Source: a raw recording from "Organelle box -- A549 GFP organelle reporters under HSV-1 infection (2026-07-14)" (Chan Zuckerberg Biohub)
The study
Live A549 human lung adenocarcinoma cells, each well carrying one GFP-tagged organelle marker, are left uninfected or infected with mCherry-tagged herpes simplex virus 1 at MOI 3 and imaged every 3 h on a spinning-disk confocal. The collection pairs organelle reporters with label-free phase, a nuclear stain and the virus signal.

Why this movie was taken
It is one of 17 uninfected control fields for this marker, beside 32 infected fields; it was not chosen for what it shows. One field, four panels: top left, GFP-tagged ATP1B3 (plasma membrane marker), a maximum projection that may not span the cells' whole depth; top right, phase reconstructed from brightfield, one plane; bottom left, the virus's mCherry channel, one plane, with no virus added to this well; bottom right, Hoechst (DNA), one plane. Seven frames, 0 to 18 h, timed from virus addition to the infected wells; 0.351 µm per pixel. Fluorescence is shown with gamma 0.7 and fixed contrast; the brightest parts can saturate. Bleaching, drift and focus are uncorrected. Cells can move, divide or detach unseen between frames.

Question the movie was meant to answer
Without virus, how do the ATP1B3 signal, the cells and their nuclei look over 18 h, as a baseline for the infected wells?

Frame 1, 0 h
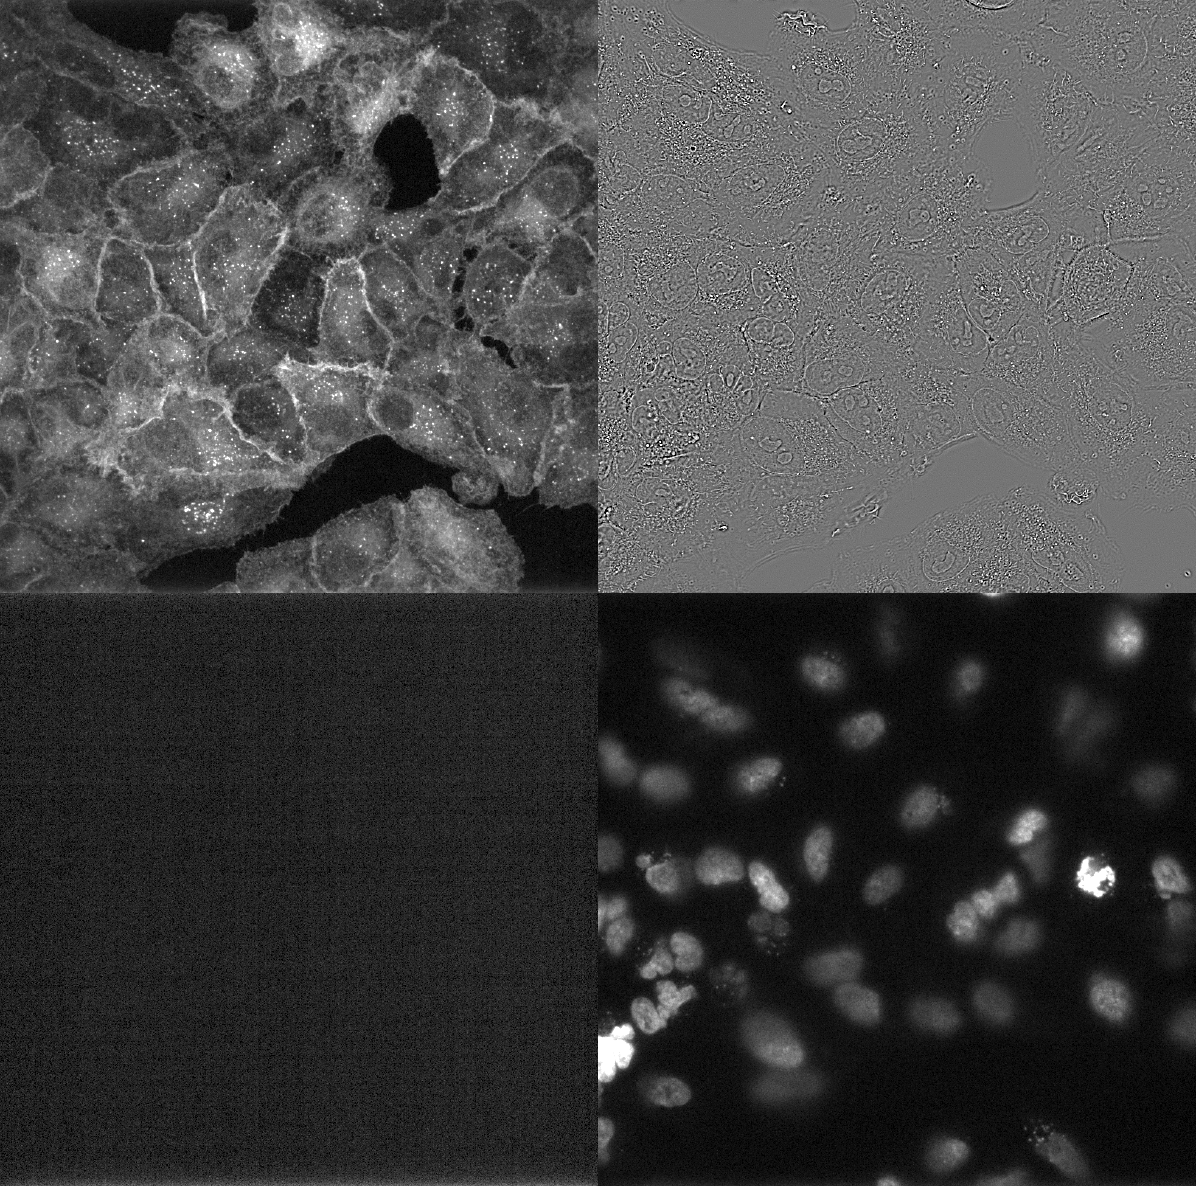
These A549 lung epithelial cells form a nearly confluent sheet, and their sodium-potassium pump can be followed through GFP-tagged ATP1B3, its β3 subunit. In other work, β subunits help the catalytic α subunit fold, leave the ER and reach the plasma membrane, where the pump maintains the ion gradients that control cell volume and drive transport. The infected wells ask whether HSV-1 disturbs this membrane, cell shape or the nucleus, where the virus replicates; this well shows what 18 h of culture does alone.

At 0 h the marker is largely where a surface protein should be: it outlines many cell-cell contacts, where two membranes lie side by side, and covers the cell surfaces and the fringed margins facing open gaps. Bright intracellular puncta are probably endosomes, lysosomes or secretory carriers. Intensity varies between neighbours, suggesting uneven expression or cell height.

Most cells are spread and in interphase, with oval Hoechst-stained nuclei and nucleoli visible in phase. Several nuclei are lobed or clustered, and some have small DNA-stained dots beside them, possibly micronuclei or dye trapped in vesicles. Two very bright, clumped DNA masses could be mitotic or dying; one frame cannot decide. The virus channel shows only background, as expected without virus.

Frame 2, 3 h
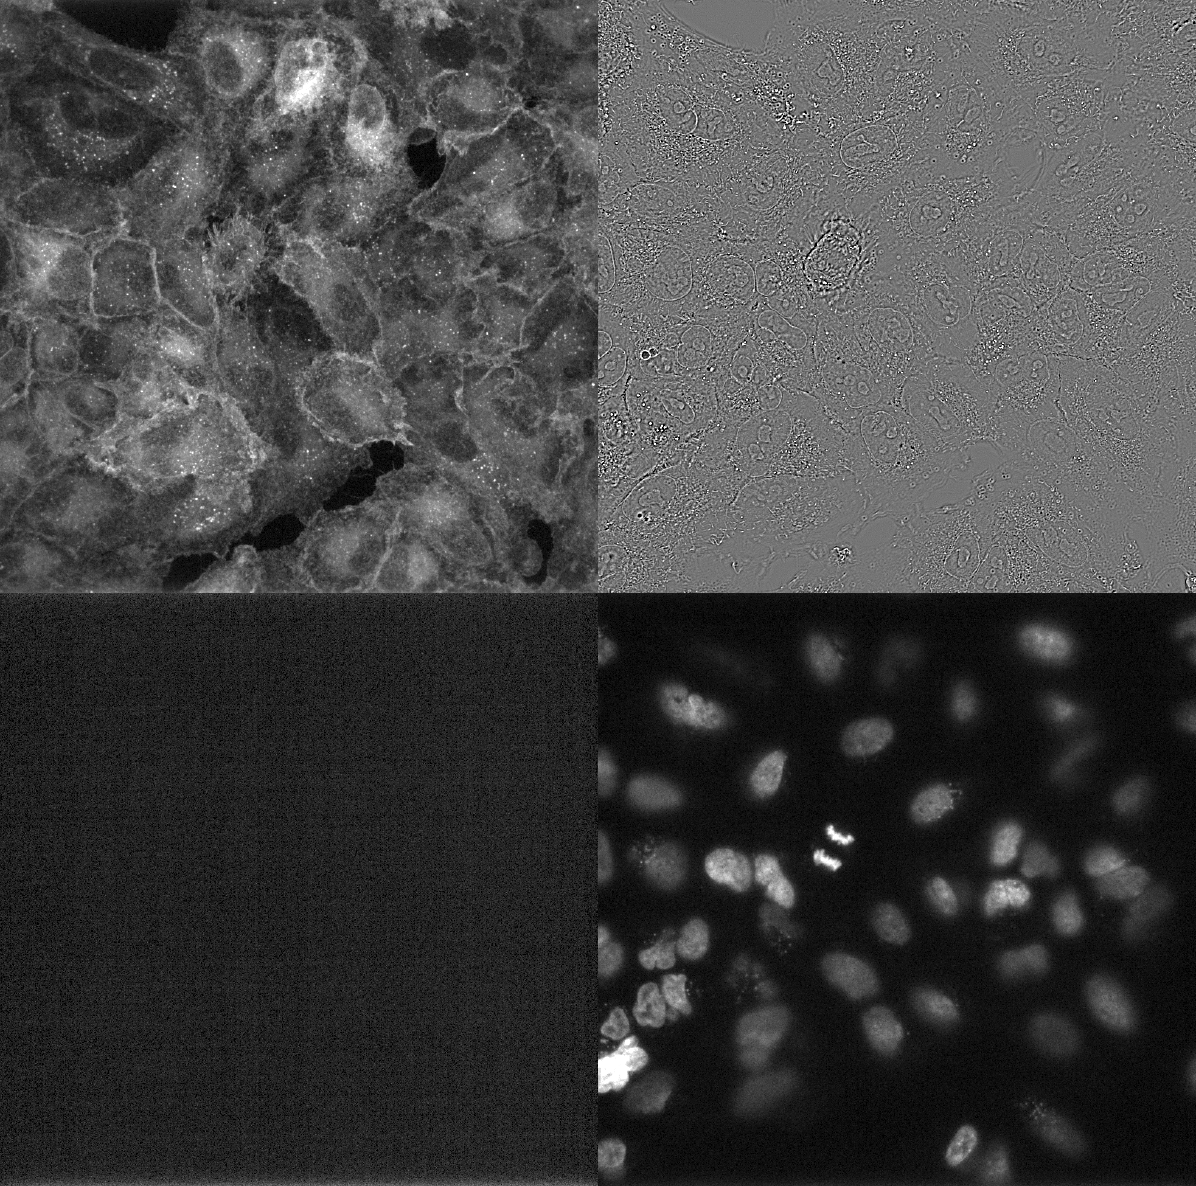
The sheet is still cycling and spreading. One central cell is in anaphase: its Hoechst-stained chromosomes form two compact, parallel plates being pulled apart by the spindle. An oval interphase nucleus lay there at 0 h, so this cell probably entered mitosis within the interval. It has rounded up in phase, and ATP1B3 still marks its surface, including a spiky fringe that is probably retraction fibres anchoring it to the substrate.

Of the two bright DNA masses at 0 h, the ring-like one is gone and only interphase nuclei lie near its position, which favours a prometaphase cell that has since divided, although the division went unseen. Its daughters cannot be named: two of these nuclei overlap, but one is larger and dimmer than the other, so they need not be sisters. The mass at the field's edge stays bright and lobed, so ordinary mitosis is unlikely; an abnormal or dying nucleus fits better.

Cells have advanced into the open spaces, cutting the uncovered area from about 7% to 2% of the field, shrinking the upper hole and breaking the lower gap into smaller pieces. ATP1B3 remains at surfaces and many contacts; its puncta are dimmer, but bleaching or focus could explain that.

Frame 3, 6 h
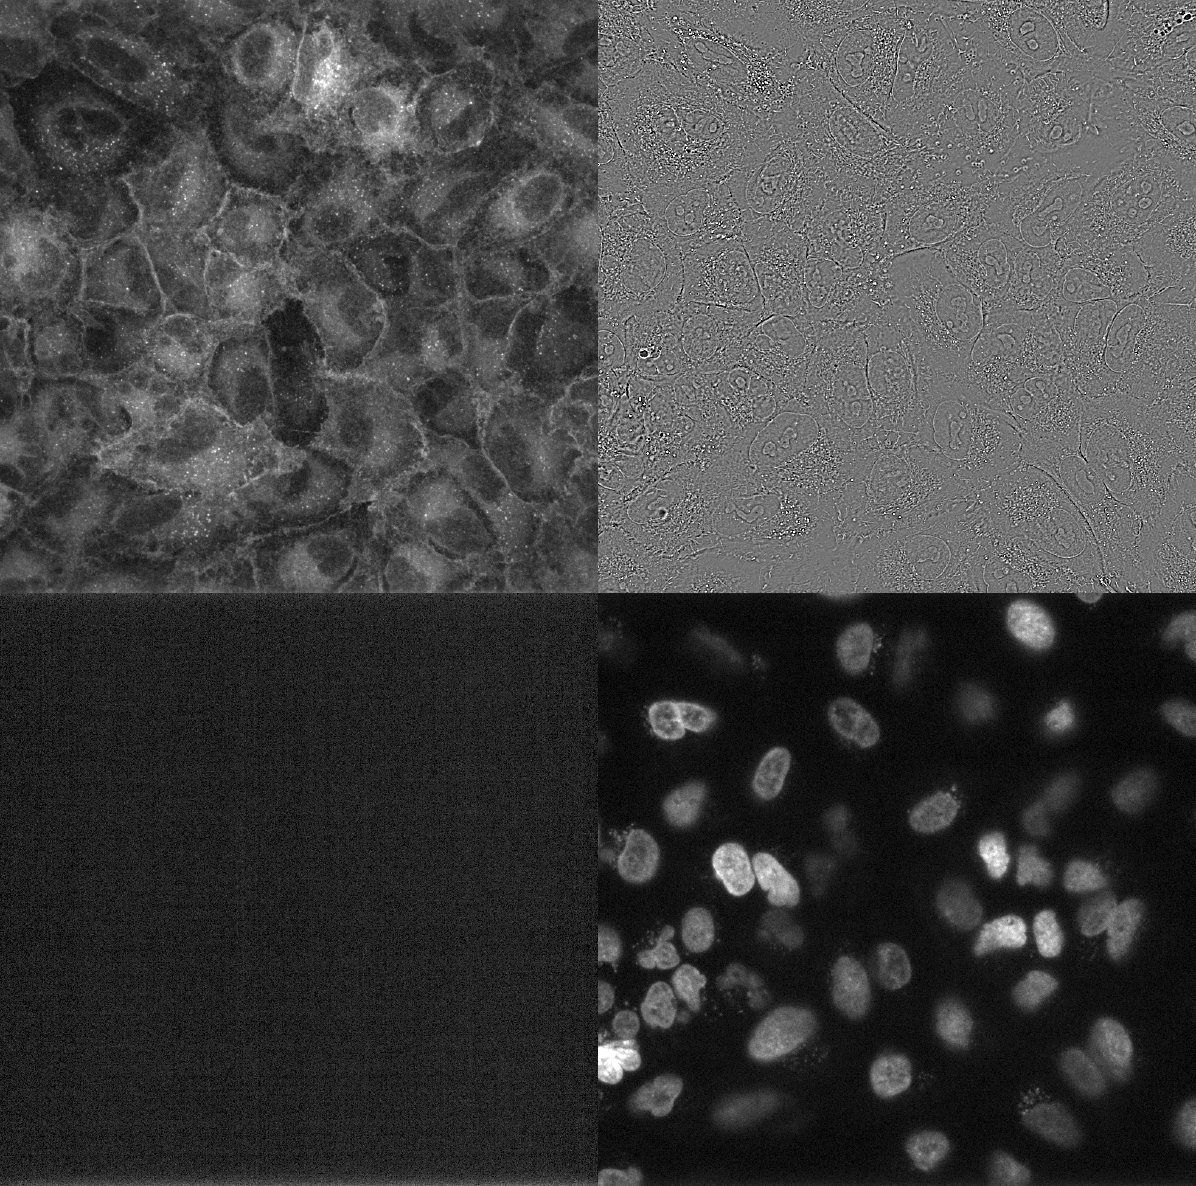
The dividing cell has completed its division, and the sheet has sealed its gaps. Where the anaphase plates lay at 3 h, two small neighbouring cells now sit, each outlined by ATP1B3 and each over small, faint Hoechst-stained DNA, so these are probably the daughters. Their chromatin has decondensed, and the pump subunit borders both cells, including where they meet. Their nuclei may look faint because they lie out of the imaged plane.

The upper hole and the lower gap are now covered, so free margins have become cell-cell contacts. Spreading and migration probably did most of this, since one division adds little area. The dark elongated patch near the centre is not a new hole: it contains a nucleus and is brighter than the bare gaps were, so it is a cell with little ATP1B3-GFP.

Even as contacts form, ATP1B3 outlines have lost about 40% of their contrast since 0 h, and only about half as many puncta stand out strongly. Bleaching, focus or thinner, more spread cells could contribute, so this is not yet evidence of protein loss.

The lobed DNA mass at the edge remains bright after 6 h, further against normal mitosis. Many nuclei look crisper, which could be a focus change rather than chromatin reorganisation.

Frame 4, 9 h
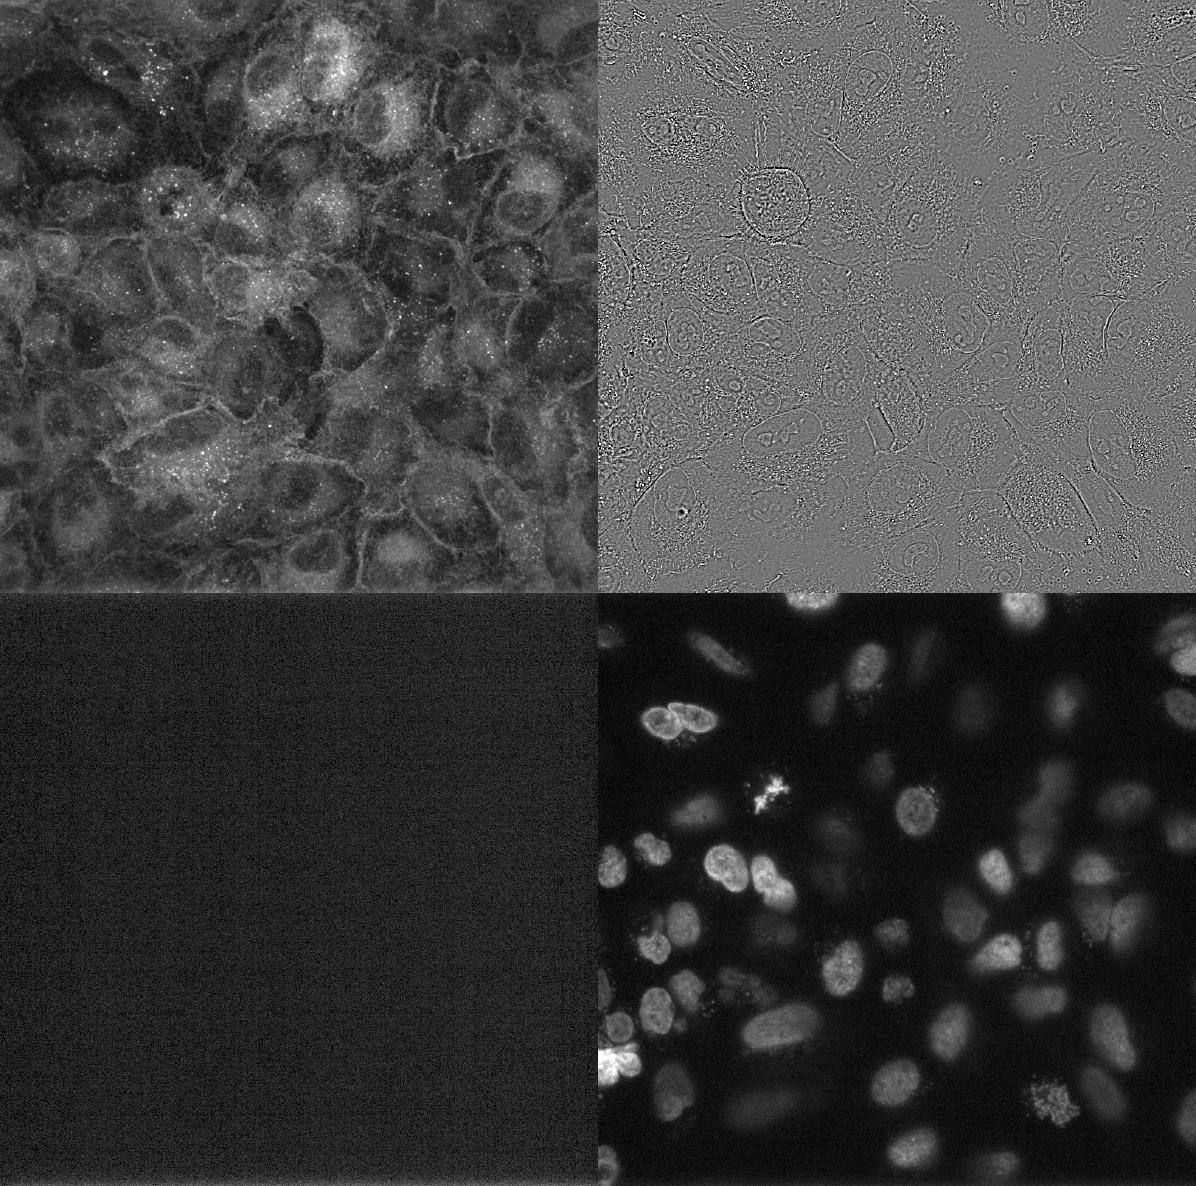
Division continues inside the closed sheet, with three cells at different stages. In the upper left, a cell that had an oval interphase nucleus at 6 h is now in mitosis. It has rounded up in phase, trailing thin, probable retraction fibres, and its chromosomes form a ragged bright bar with small DNA-stained specks around it. This fits prometaphase or an incompletely aligned metaphase, and some specks may be chromosomes not yet captured. Its ATP1B3 puncta look bright, perhaps because rounding stacks vesicles in the projection.

Near the lower right, another nucleus has condensed into separate grains with a ragged border. The smooth nuclear outline and nucleolus seen in phase at 6 h can no longer be made out around them, so the envelope has probably broken down or is about to: late prophase or early prometaphase, before full rounding.

The central cell with little ATP1B3-GFP has probably divided unseen: two small nuclei replace its single one, and its dark area has split in two. Both daughters remain dim, so low reporter expression was probably inherited.

The lobed DNA mass at the edge persists, and the virus channel stays at background, so these chromatin changes belong to the uninfected baseline.

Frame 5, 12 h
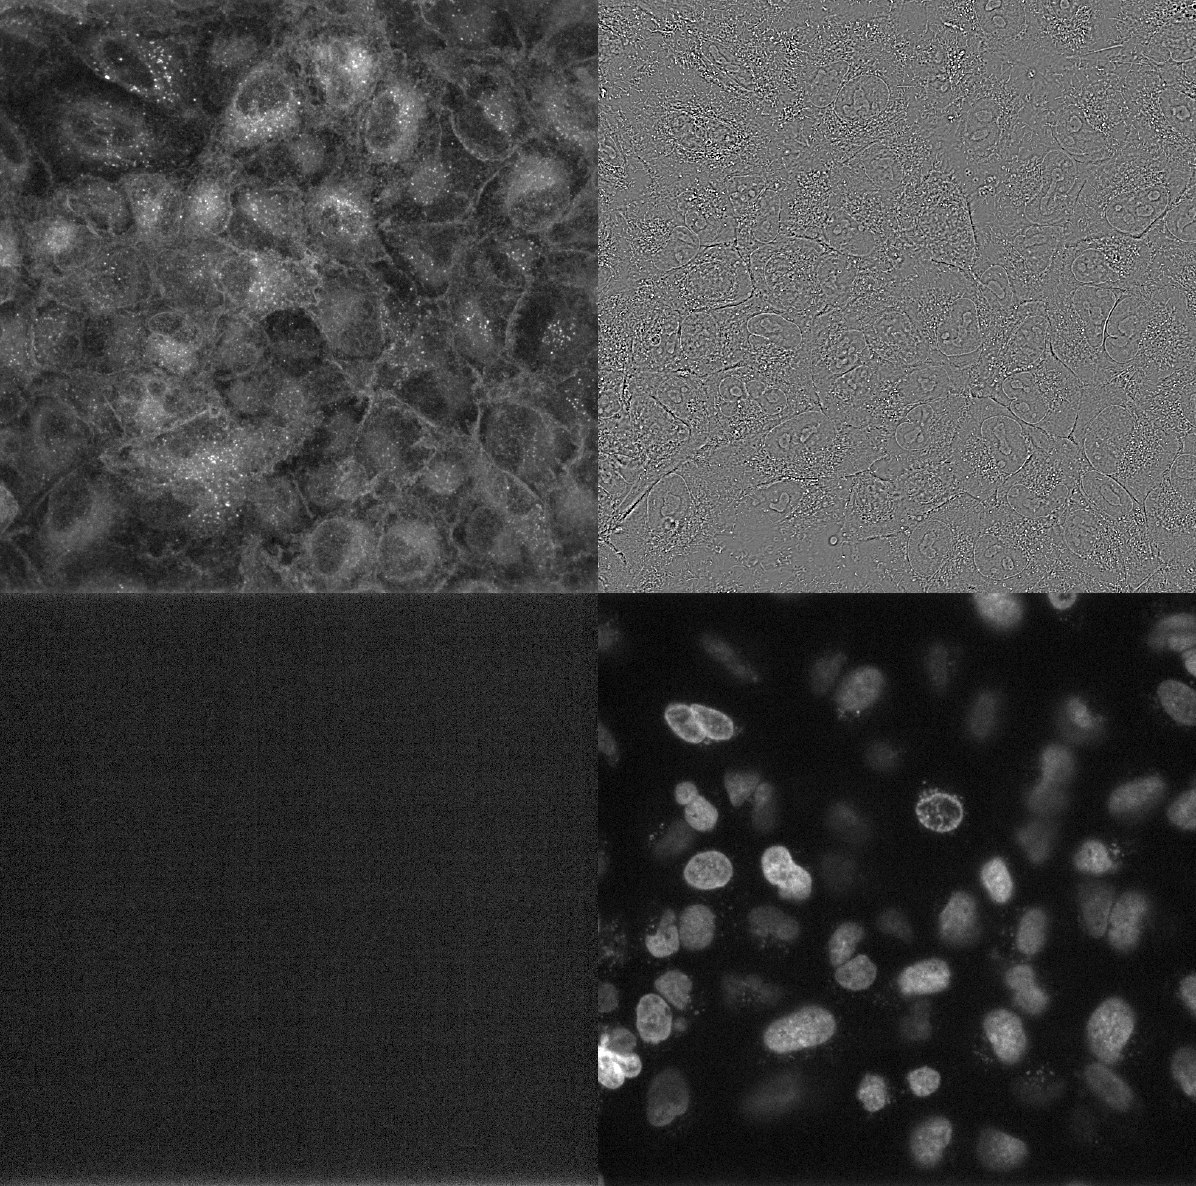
The sheet keeps dividing even though its gaps have closed, so contact has not stopped the cell cycle. The upper-left mitotic cell has probably completed division: its rounded body and chromosome bar are gone, and two small interphase nuclei lie close together there, in cells that have flattened again.

To its right, another nucleus has entered prophase. Its chromatin, even at 9 h, is now condensed into threads and a bright rim, probably chromosomes lying against a still-intact nuclear envelope. The cell remains spread.

The lower-right cell with grainy chromosomes at 9 h has probably divided too: two faint interphase nuclei, each with a few DNA-stained dots nearby, now lie where only its condensed chromosomes were. They are probably faint because they lie above or below the imaged plane. Near the lower centre, two small, compact nuclei have replaced a single oval one, and beside the low-expressing cell two small touching nuclei have replaced a larger oval, suggesting two further unseen divisions.

ATP1B3 still marks contacts and puncta, and one low-expressing central cell remains clearly dark. The lobed edge mass persists, and the virus channel stays at background.

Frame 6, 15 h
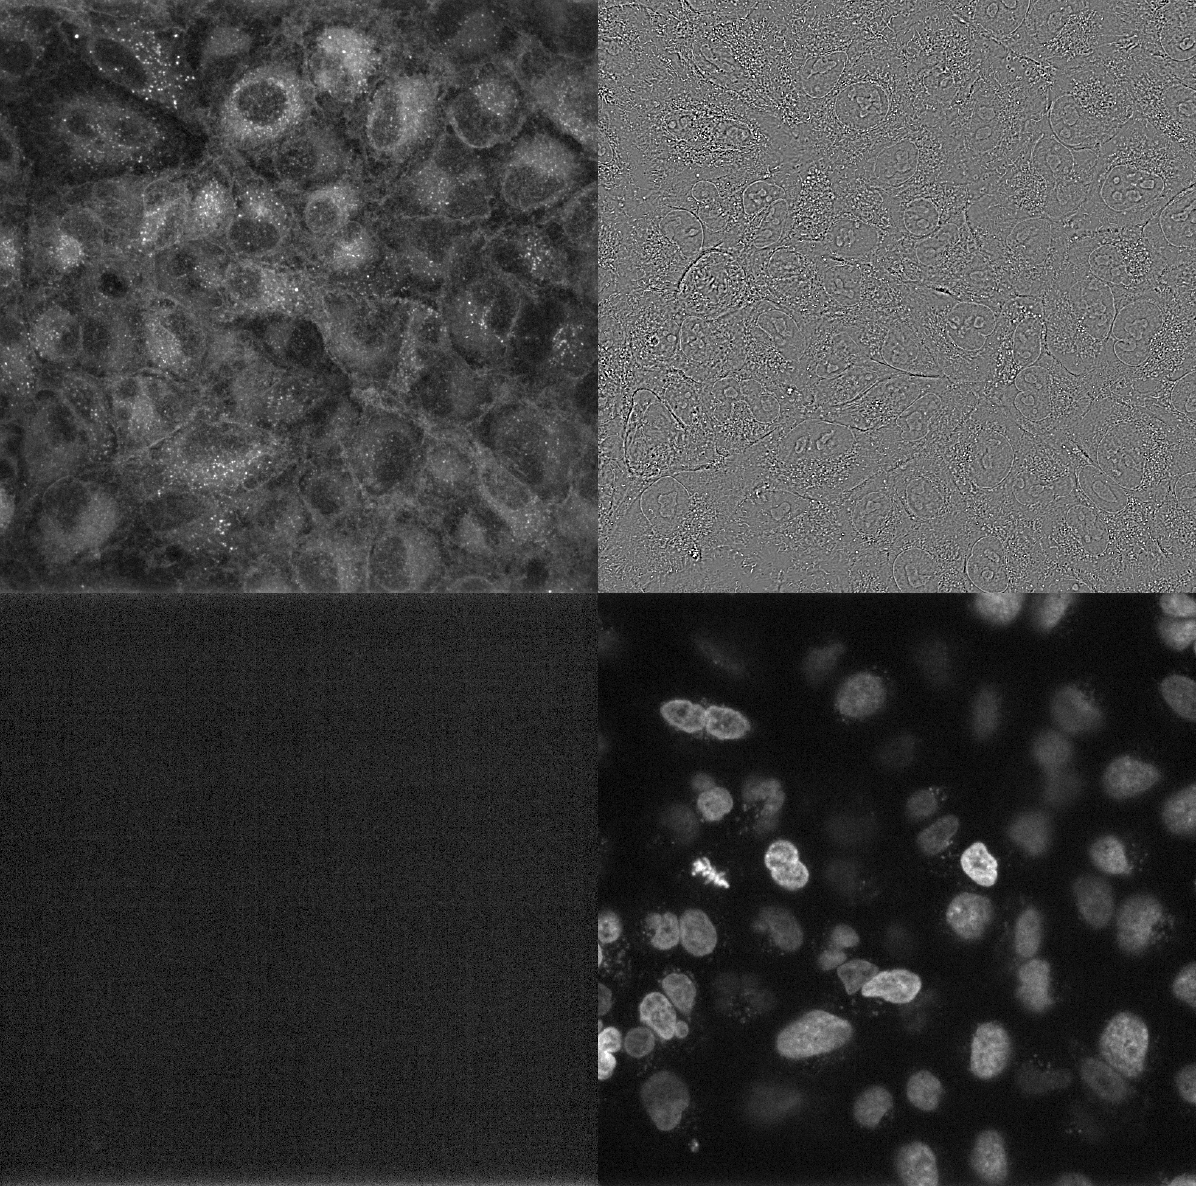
The uninfected cells keep passing through mitosis at normal-looking stages. The cell in prophase at 12 h has probably divided: its condensed nucleus is gone, and two small, smooth interphase nuclei lie side by side there. This supports reading that condensation as prophase, and suggests that division and chromatin decondensation both fit within 3 h.

To its left, a cell with an oval interphase nucleus at 12 h has now entered mitosis. Its chromosomes form a short, intensely stained bar with ragged arms, fitting a metaphase plate seen edge-on or late prometaphase, and the cell has rounded up in phase. ATP1B3 is sparse around the chromosomes, probably because the spindle region excludes vesicles and other membranes.

Elsewhere the sheet stays closed, and ATP1B3 still marks contacts and puncta. Less of the lobed edge mass is in view, so its fate is unclear. The virus channel remains at background.

